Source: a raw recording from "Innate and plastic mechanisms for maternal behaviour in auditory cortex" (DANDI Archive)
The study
Pups away from the nest emit ultrasonic distress calls, and virgin females can learn to retrieve them while co-housed with a mother and litter. The authors imaged excitatory or inhibitory auditory cortex neurons in female mice during pure tones, recorded pup calls and tempo-morphed calls, to ask how much sensitivity to calls is innate and how experience and oxytocin shape it.

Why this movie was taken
It is one of many recordings made before, at and after first retrieval. This C57BL/6 virgin female was co-housed, tested for retrieval every 12 h, and imaged in vivo 24 h after first retrieving. Pure tones in half-octave steps were played; sound times are not stored. One grey panel shows two-photon imaging of a calcium indicator (type not recorded) in excitatory neurons; a cell brightens as calcium rises with firing. The clip covers 59.14 s (232 frames, about 0.26 s apart), an excerpt of a longer recording. A 3-frame running mean (0.8 s) blurs fast changes. Contrast is fixed, gamma 0.7; motion and bleaching are uncorrected. The scale is not recorded, and the picture may be rotated or mirrored. The clip was not chosen for its content and may be uneventful.

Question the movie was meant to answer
Which excitatory neurons, if any, change in brightness while tones are played, and when?

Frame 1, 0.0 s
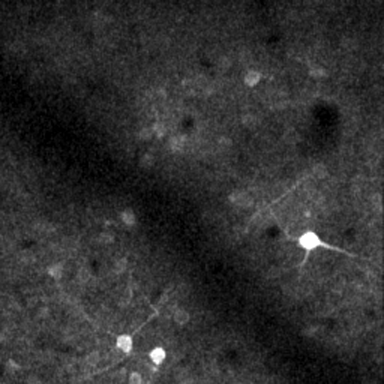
This patch of auditory cortex holds excitatory neurons loaded with a calcium indicator, in a female that began retrieving pups a day earlier. Sound-driven input reaches such cells through the thalamus and local circuits. When they spike, voltage-gated channels admit calcium, the indicator brightens, and the signal then decays as calcium is pumped out and buffered. The tones test which frequencies recruit which cells; in other work, responses in mouse auditory cortex are typically sparse and variable from trial to trial.

At the start, most neurons are dim, some with faint ring-like somata, in a diffuse glow that is probably neuropil, the mesh of dendrites and axons. Three neurons stand out. One is saturated, with thick proximal dendrites visible; two others form a close pair across the broad dark band, one apparently extending thin, branching processes. A single frame cannot separate recent firing from high indicator expression or raised resting calcium, and saturation could hide further rises in the brightest soma, making its dendrites the better readout.

The band is probably the shadow of a surface vessel absorbing light, so silence there cannot be inferred. The smaller dark spots may be vessels in cross-section or unlabelled cells. This frame is the baseline against which transients must be judged.

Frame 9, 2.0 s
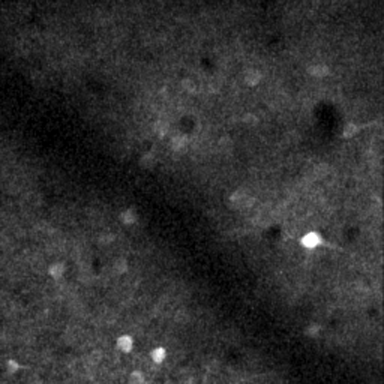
Several excitatory neurons change their calcium here: some clear an earlier load while others fire. The brightest neuron's soma stays saturated, but its thick dendrite loses more than half its signal in two seconds; thin processes have much membrane for little volume, so pumps can probably empty them first. The left member of the close pair dims slightly by 0.5-0.8 s, rises to its brightest at 1.3 s as its branches partly return, then falls, which fits a second spike burst with calcium entering the dendrites too. Saturation in the right member would hide a similar rise.

Two quieter cells light up. A small cell with a short process at the tissue edge near the pair rises from 1.3 to 2.0 s, and a neuron beside the large dark spot climbs out of the background with its process from 1.5 s. The upper-field soma dims gradually.

The faint ring-like somata and the vessel-like spots keep their places and most of their brightness, so these opposite changes in different cells fit separate calcium signals better than a shift of the tissue in depth. Whether tones or spontaneous firing drive them cannot be told without sound times.

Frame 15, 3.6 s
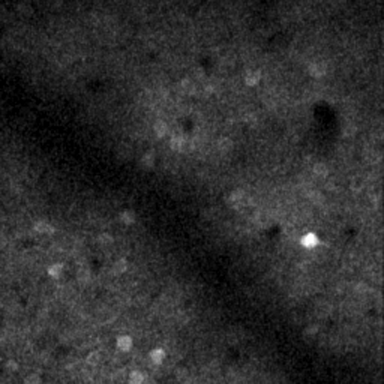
The neuron beside the large dark spot completes a brief calcium transient. Its soma and process peak at 2.3-2.6 s and lose half their added brightness in about 0.7 s, leaving little by 3.6 s. A rise of under a second and a smooth, slower fall is the shape expected of a short spike burst followed by clearance; half-decays of 0.65 to 1.8 s have been reported for GCaMP6s in mouse motor cortex, depending on how it was expressed (PMC4177405), although the indicator here is unknown. Its dimmer centre fits an indicator kept out of the nucleus. The ring-like soma below the spot holds nearly the same contrast throughout, so the plane need not have moved.

The other active cells are clearing calcium. The brightest neuron leaves saturation and shrinks to a bright core as its last process fades. Both members of the close pair dim steadily, the right one slightly later than the left, and the small cell at the tissue edge falls from its 2.0 s peak to near its resting level by about 3.1 s. Steady somata elsewhere argue against a field-wide dimming. No tone response can be assigned.

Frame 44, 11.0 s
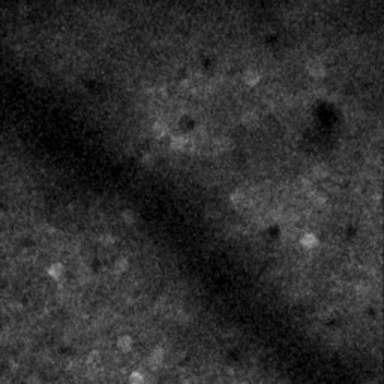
One excitatory neuron in the upper field gives the first series of repeated calcium transients. Its soma rises to a peak near 4.6 s, falls to its resting level by 6.1 s, peaks again near 8.0 s, dips, rises a third time at 9.5-10.0 s and is dim by 11.0 s, while its neighbour nearer the large dark spot stays flat. Repeated rise and fall in one cell fits spike-driven calcium entry and clearance. Without sound times, none of the rises can be tied to a tone. A small cell beside the band's upper end and a short process at the opposite band edge brighten for less than a second around the first rise, probably brief activity as well.

The brightest neuron fades smoothly through most of these seven seconds to a moderate level by about 10 s. With nearby vessel-like spots and somata steady, calcium slowly falling from a high level after earlier sustained firing is the simplest reading. In the close pair, both members dim, the right one to a faint soma and the left to a stable faint ring, while the neuron below them stays bright, so the pair's loss is not a field-wide dimming.

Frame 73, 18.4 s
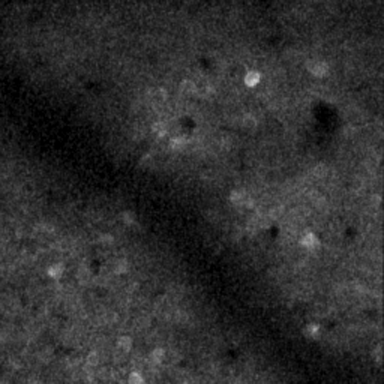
The upper-field excitatory neuron gives its clearest calcium rises so far. Its soma is nearly lost in the neuropil at 13.6-15.1 s, climbs from 15.9 s to a peak near 17.2 s, dips by 17.9 s and is rising again at 18.4 s, while its neighbour stays nearly steady and the vessel-like spots hold their places. Two rises so close together suggest a second burst before the first calcium load was cleared. The dim centre at 17.2 s fits an indicator kept out of the nucleus.

Other neurons fire at different times. A ring-shaped cell above the neighbour peaks near 12.2 s; the once-brightest neuron flares at 13.6 s; the right member of the close pair rises near 14.8 s as fine neurites appear beside it; a soma at the tissue edge beyond the band's end peaks at 16.4 s; and the neuron beside the large dark spot brightens with its process at 17.7 s and decays within about a second. A small cell beside the dark band rises by 13.6 s, fades, and rises again by 18.4 s. Each rise is fast and each fall slower, which fits calcium signals, and their staggering fits sparse recruitment, by different tones or spontaneously.

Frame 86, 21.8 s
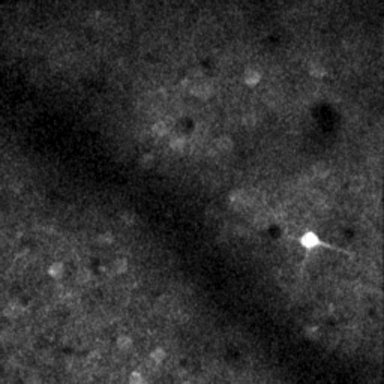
The once-brightest excitatory neuron is probably firing in bursts again, giving its strongest calcium rise since the start. Its soma brightens from 18.9 s to a first peak near 20.2 s, falls back partly by 21.2 s, then surges close to saturation by 21.8 s, suggesting that a second burst added calcium before the first load was cleared. Its thick dendrite strengthens, fades faster than the soma and strengthens again in the surge, and a second process emerges; back-propagating spikes could carry calcium entry into both.

The right member of the close pair gives a brief transient of its own, rising at 20.0 s, peaking at 20.5 s and nearly gone by 21.5 s while the left member stays flat. The upper-field neuron peaks near 18.9 s, declines to about 20.2 s, makes a smaller rise near 21.0 s and is dim by 21.8 s. The small cell beside the dark band stays bright until about 20.2 s and then clears. The vessel-like spots and steady somata hold their places, so these separate time courses fit cell-specific activity, evoked or spontaneous.

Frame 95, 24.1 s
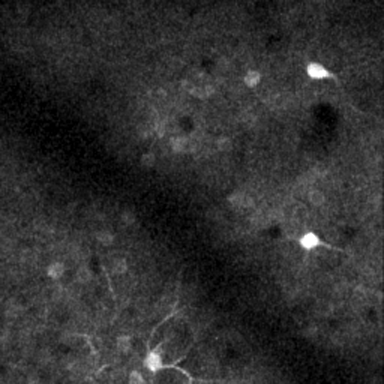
Several excitatory neurons fire in quick succession, the most widespread activity so far. The upper-field neuron, which had been declining, brightens abruptly to a peak near 22.8 s and decays through 24.1 s, the fast rise and slower fall expected of a spike burst followed by clearance. A neurite near the tissue edge lights for about a second around 22.5 s, probably a dendrite of a neuron outside the plane. A smaller cell near the upper-field neuron peaks at 23.3 s and fades. The neuron near the large dark spot, steady until now, then goes from faint to saturated within about a second by 24.1 s, with a process lighting up alongside its soma.

Across the dark band, a soma with branching dendrites brightens from 23.6 s. It sits about two-thirds of a soma width from where the close pair's right member shone at the start and carries different branches, so it is probably a second neuron partly overlapping that one. Neurites around it appear at the same moment, as expected if calcium enters its dendrites with spiking. The once-brightest neuron stays near saturation, its dendrites strongest at 23.3-23.6 s and weaker by 24.1 s.

Cells already in view rise while steady somata keep their contrast, so activity, tone-evoked or spontaneous, explains this better than a change of depth.

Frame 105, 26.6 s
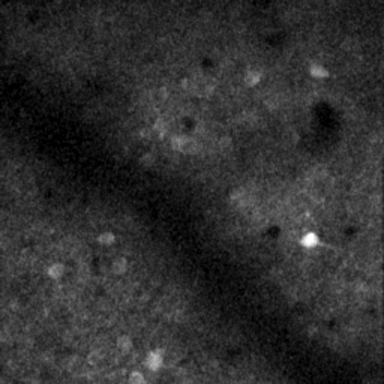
The burst of activity is subsiding, and the neuron near the large dark spot is probably clearing its calcium. Its saturated soma declines steadily, losing half its added brightness in a little over one second, and its process fades with it, while the upper-field neuron holds nearly level, so this is not a field-wide dimming. A smooth fall with no new rise suggests that spiking stopped and pumps and buffers took over.

Across the dark band, the branching neuron beside the close pair's right member dims more gradually in its soma, while most of its long branches and the neurites around it fade within about a second. Thin dendrites can clear calcium faster than the soma, and the steady somata nearby change little, so clearance explains this order without a shift of the tissue.

The once-brightest neuron stays very bright, its dendrite recovering slightly at 24.6-24.8 s before weakening, which fits some continued firing followed by slow clearance. A small cell beyond the band begins a modest rise at about 25.9 s and is brightest by 26.4 s, probably a small burst of its own.

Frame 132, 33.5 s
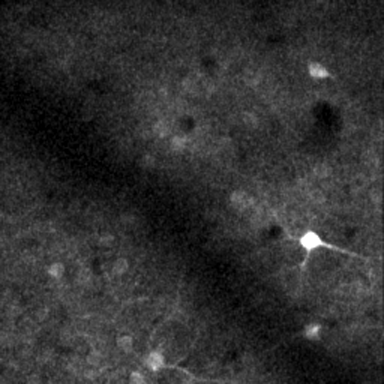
The once-brightest excitatory neuron spends most of this stretch clearing calcium, then fires a strong new burst. Its soma dims until about 28.9 s, makes two small recoveries at 30.5 and 32.0 s, then saturates by 33.5 s with three dendrites lit. Two of these processes were already faintly in view, so calcium entry, perhaps driven by back-propagating spikes, explains their brightening.

The neuron near the large dark spot fires twice, with a small rise at 28.4 s and a large one that peaks at about 32.8 s and is already falling by 33.5 s. The cell beside the spot follows it with a small transient at 33.0 s. Then the branching neuron next to the close pair's right member regains its soma signal and long branches, and a soma at the edge of the dark band rises sharply. The upper-field neuron rises briefly near 28.7 s but is almost lost by 33.5 s.

A small cell beyond the band's upper end rises to a peak at 30.0 s and fades within about two seconds, a clear brief transient. This near-coincident firing at 32-33.5 s may be evoked or spontaneous; because the cells rise in sequence and each keeps its own time course, a shared focus change is a poor explanation.

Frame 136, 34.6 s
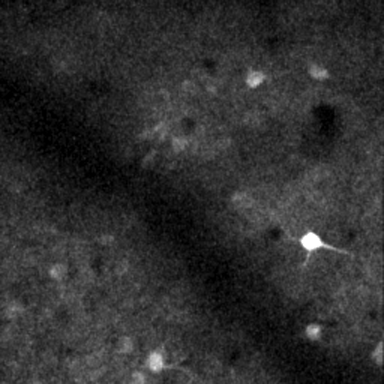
The upper-field excitatory neuron fires again, refilling with calcium after its signal was almost lost. Its soma is a faint disc at 33.5 s, brightens steeply to 34.3 s and then levels off, while its neighbour near the large dark spot dims. Opposite trends in two adjacent somata argue against a shared brightness change and fit spiking in one as the other clears calcium, evoked or spontaneous.

Other cells are out of step with it. The cell at the dark band's edge and the branching neuron beside the close pair's right member peak near 34.1 s, and the latter's long, curving branches are mostly gone by 34.6 s although its soma stays bright. A soma at the tissue edge rises from 33.8 s and is bright by 34.6 s. The once-brightest neuron stays saturated as its dendrites weaken, as expected when thin processes clear calcium before the soma.

The tissue also jolts slightly here, by less than a tenth of a soma's width sideways, and some faint rings soften, so a small change of depth may add to the loss of fine neurites. It cannot produce rises in some cells and falls in others.

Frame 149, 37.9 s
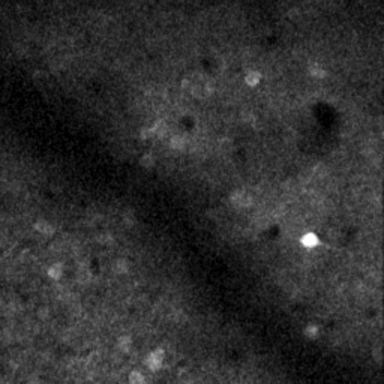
The active excitatory neurons are mostly clearing calcium now, after the firing seen around 33-34 s. The once-brightest neuron loses its dendritic signal over three seconds, apart from a small recovery near 36.1 s: the lower branch is barely visible by 36.9 s, and the thicker one shrinks to a stub by 37.9 s. Its soma stays nearly saturated, though its bright core narrows slightly. Thin dendrites have more membrane for their volume, so pumps can empty them faster than the soma, and this slow, ordered fade fits calcium clearance.

Beside the close pair's left member, the bright soma becomes elongated at about 35.6 s as the pair's original right member makes a small rise next to the fading branching neuron, which supports two overlapping cells. The soma at the tissue edge dims steadily. The small cell at the dark band also dims, with a slight second rise at 36.4-36.6 s. Other faint somata and the neuropil stay nearly steady, arguing against field-wide dimming. The upper-field neuron falls until 36.4 s, recovers modestly at 36.9-37.4 s, then dims again; a small burst is possible, but no strong new transient appears.

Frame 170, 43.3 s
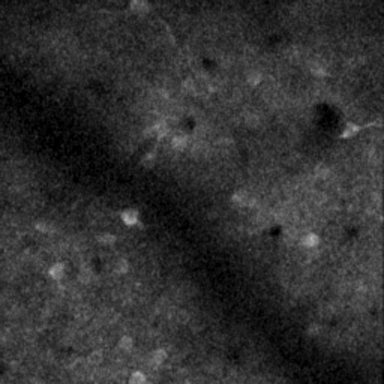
The once-brightest excitatory neuron is emptying its calcium load without refilling it: its soma falls smoothly from near saturation to moderate brightness over five seconds, and its last dendritic stub disappears. Steady somata elsewhere argue against field-wide dimming, favouring clearance after firing stopped. The overlapping pair of somata beside the close pair's left member also dims.

Other neurons fire briefly and in turn. Across the band, a triangular soma with a descending process jumps up at 38.4 s, peaks at 38.9 s and is nearly gone by 40.5 s, while the soma touching it stays steady. At 39.4-39.7 s a cell at the opposite band edge peaks with a long, curved dendrite, which vanishes before its soma fully fades. The upper-field neuron makes a modest rise at 41.0-42.0 s and then dims. Another band-edge cell, faint at 41.5 s, rises steeply to a peak at 43.0 s, and the neuron beside the large dark spot lights up with its process over the same half second.

The tissue moves sideways slightly from about 41 s, but the steady somata keep their contrast, so these fast, cell-by-cell rises fit spike bursts, tone-evoked or spontaneous, better than a change of depth.

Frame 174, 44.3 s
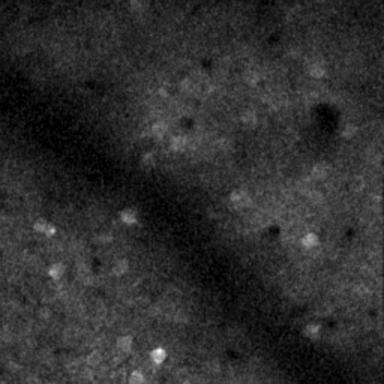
The original right member of the close pair fires a burst here. Its soma is faint at 43.5 s, brightens sharply by 43.8 s with a dimmer centre, and is still climbing at 44.3 s, while the pair's left member and the soma below barely change. A jump confined to one cell already in view fits spike-driven calcium entry, with clearance not yet overtaking it. It lies where that neuron shone at the start, not where the branching neuron beside it was active later, so the two are probably separate cells. The signal may be tone-evoked or spontaneous.

The neuron beside the large dark spot and its process fade together, losing half their added brightness in about 0.8 s, as expected when calcium is cleared after a short burst; the faint ring-like somata near it do not change with it. The band-edge cell dims more slowly from its own recent peak. A small bright body touching a faint soma brightens abruptly at 44.0 s and holds, probably another brief transient, and the small soma by the dark band brightens gradually.

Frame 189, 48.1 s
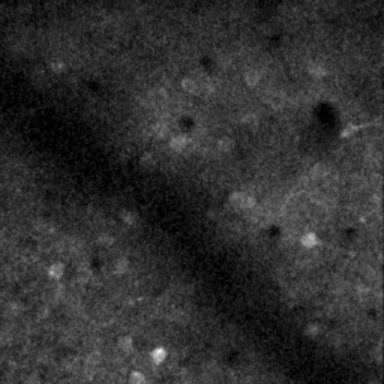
The close pair's original right member fires repeatedly. Its soma falls to 45.1 s, rises again to about 45.6-45.8 s, dims by 46.6 s, then jumps to its brightest at 47.4 s and is already falling by 48.1 s, while the left member and the soma below barely change. Three rises within four seconds, counting the one just before, fit successive spike bursts with incomplete clearance between them, tone-evoked or spontaneous. The once-brightest neuron also rises modestly to 46.9 s and falls back, a probable small burst.

Other cells mainly lose signal: the band-edge cell declines gradually to a faint soma, and the soma by the small dark spot at the band's edge dims after about 47 s, as expected when calcium clears. The small bright body touching a faint soma fades by about 45.6 s.

Near 47.5 s thin neurites and a small cell beyond the band's upper end brighten briefly, and from 47.9 s the neuron beside the large dark spot rises steeply again with its process. Its sharp rise, seen while steady somata keep their contrast, is probably another burst in that cell.

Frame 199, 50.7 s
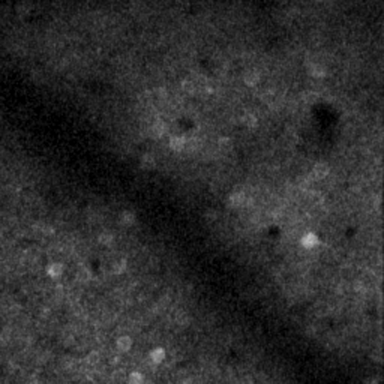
The neuron beside the large dark spot completes another brief calcium transient. Its soma and process peak at 48.4 s, lose half their added brightness in about 0.7 s and are near rest by 50.4 s, a fast rise and smooth fall that fit a short spike burst followed by clearance. The ring-like soma below it and the vessel-like spots stay as they were, so the plane need not have moved. A curved neurite fades early in the same stretch, perhaps a dendrite clearing its own calcium.

The once-brightest neuron probably fires a small burst: its soma is fairly steady until 48.9 s, brightens modestly to about 49.9 s as a thin process strengthens slightly beside it, then eases off by 50.7 s. The modest size suggests few spikes.

Across the band, the close pair's right member falls until about 48.6 s, stays nearly level to 50 s and then dims, so some firing may briefly have balanced clearance. The left member remains a faint, stable ring. No convincing new widespread response appears.

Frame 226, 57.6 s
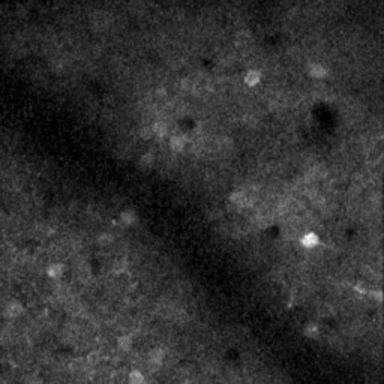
Excitatory neurons fire in sequence here, giving some of the clearest transients in the clip. First, the close pair's right member rises sharply from 51.5 s to a peak at 52.2 s, with long neurites lit nearby, then clears most of its calcium by about 54.5 s. The once-brightest neuron rises to 53.3 s with its processes lit, eases off to 54.8 s, then peaks higher near 56.1 s, suggesting two bursts with incomplete clearance between them.

The neuron near the large dark spot goes from faint at 53.0 s to saturated at 54.0 s with a short process lit, then dims progressively. The upper-field neuron stays faint at 54.3 s, peaks at 55.0 s, falls nearly to rest by 57.1 s and begins a second rise by 57.6 s. Surrounding somata and vessel-like spots barely change, so spike-driven calcium entry fits; a tone or spontaneous activity could drive it.

A band-edge cell rises modestly near 54.0 s and again near 56.3 s, and the small cell at the other band edge rises from 55.3 s. By 57.6 s a neurite near the tissue edge begins to brighten, probably a dendrite of a neuron mostly outside the plane.

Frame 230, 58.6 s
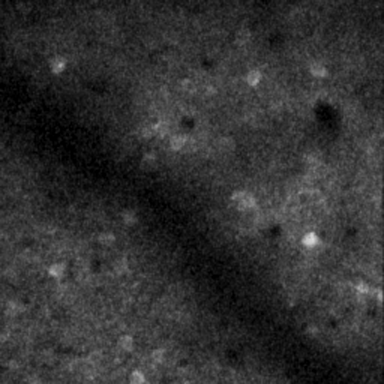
One excitatory neuron beside the upper end of the dark band fires a brief burst. Its soma is barely above the neuropil at 57.6 s, emerges by 57.9 s, is brightest at 58.4 s and stays bright at 58.6 s. The upper-field neuron also completes a second rise, peaking at 57.9-58.1 s before dimming, while its neighbour near the large dark spot changes little, so these rises are not shared by the field. Tones or spontaneous input could drive them.

The once-brightest neuron loses its remaining thin process and its soma dims, as expected when spiking slows and calcium is cleared. The band-edge cell fades gradually, which also fits clearance.

The neurite near the tissue edge brightens strongly and remains bright to 58.6 s, probably a dendrite filling with calcium in a neuron mostly outside the plane. A short process near the band brightens and fades within a second. The diffuse neuropil signal also climbs by a few percent. The tissue moves slightly over this second, so fine detail may change with it, but that movement is too small to account for the strong rises.

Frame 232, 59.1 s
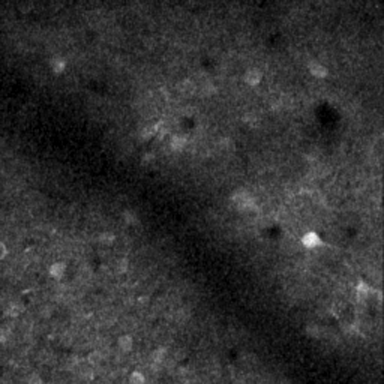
Calcium is still changing in a few cells as the clip ends. Across the band, a ring-shaped soma at the tissue edge and several short neurites, probably dendrite segments, emerge by 58.9 s and are clear at 59.1 s, while the established somata between them keep their brightness. Calcium entering the dendrites of one or a few neurons could light such scattered segments together, but the tissue also moves slightly here, so a small depth change may help to expose them. On the other side, the neurite near the tissue edge stays bright and finer processes appear around it.

The once-brightest neuron brightens modestly and regains a thin process, reversing its earlier dimming. Soma and dendrite rising together, as in its larger events, fit a small burst better than focus alone.

The neuron beside the band's upper end stays bright at 58.9 s, then dims slightly by 59.1 s, as a brief burst gives way to calcium clearance. The upper-field neuron keeps fading while its neighbour near the large dark spot holds nearly steady, so their decline is not field-wide.

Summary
Sound-driven and local input makes excitatory neurons in auditory cortex spike. Calcium enters, brightens the indicator, and is then pumped out and buffered. In this female, perhaps two dozen cells and processes showed brief, staggered calcium rises while most somata stayed dim and steady.

The brightest neuron began saturated and faded by about 10 s. After a small flare at 13.6 s it surged at 20-24 and 33.5 s, faded by 43 s, then surged near 53 and 56 s. Its main dendrites broadly followed its soma and faded first. The upper-field neuron rose near 4.6, 8, 10, 17, 19, 22.8, 34.5, 42, 55 and 58 s, and its neighbour near 24, 28.4, 32.8 and 54 s. The neuron beside the large dark spot gave brief transients near 2.5, 17.7, 33, 43.3 and 48.4 s. The close pair's right member, saturated at 0 s, rose again near 15, 20.5, 44.3, 45.6, 47.4 and 52.2 s; a branching neuron partly overlapping it fired near 24 and 34 s. Activity was densest at 22-24 and 32-34 s. The diffuse neuropil signal changed by only a few percent, and no field-wide wave appeared.

The tissue moved little. Slight movement near 34-35, 41-43 and 58-59 s may have altered fine neurites.

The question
Partly answered. The movie shows which neurons changed calcium, and when, but sound times are missing, so no rise can be called a tone response or given a frequency. Rises bunched at some moments but had no dependable regular spacing that could stand in for the sound times. The strongest cases are the once-brightest neuron, the upper-field neuron, its neighbour, the neuron beside the large dark spot and the close pair's right member. Each rose fast and fell more slowly while nearby somata stayed steady. Single-event cells, such as the triangular soma at 38.9 s and the cells at the band's edges and upper end, are also convincing. The neurites at 59.1 s are the weakest case, because they coincide with slight movement.

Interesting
1. The once-brightest neuron rises to saturation repeatedly and clears over many seconds. It may be unusually excitable, driven by several tones, or strongly expressing indicator with slowed calcium clearance. I am fairly sure of the rises, not the cause. Aligning it to sound times, silent-period imaging and targeted patch recording would help separate these.

2. Some neurons are almost invisible at rest and appear, with dendrites, only for a second or two. The one beside the large dark spot does so repeatedly, its larger events fading by half in about 0.7 s. This looks like tissue sliding through focus, but the faint ring-like somata barely change. In another recording of this same field, where the plane does differ, some of those somata are faint or missing. I am fairly confident these are sparse spike bursts. Repeated imaging with a calcium-insensitive marker would test it.

3. Two overlapping somata lie at the close pair's right side, about two-thirds of a soma width apart. One was bright at 0.0 and 48.1 s, the other, with curving branches, at 24.1 and 33.8 s, and both were visible together near 35.6 s. They are probably two neurons firing at different times, which a single outline would merge into one falsely busy cell. I have fairly high confidence. A depth stack or fast volumetric imaging would settle it.

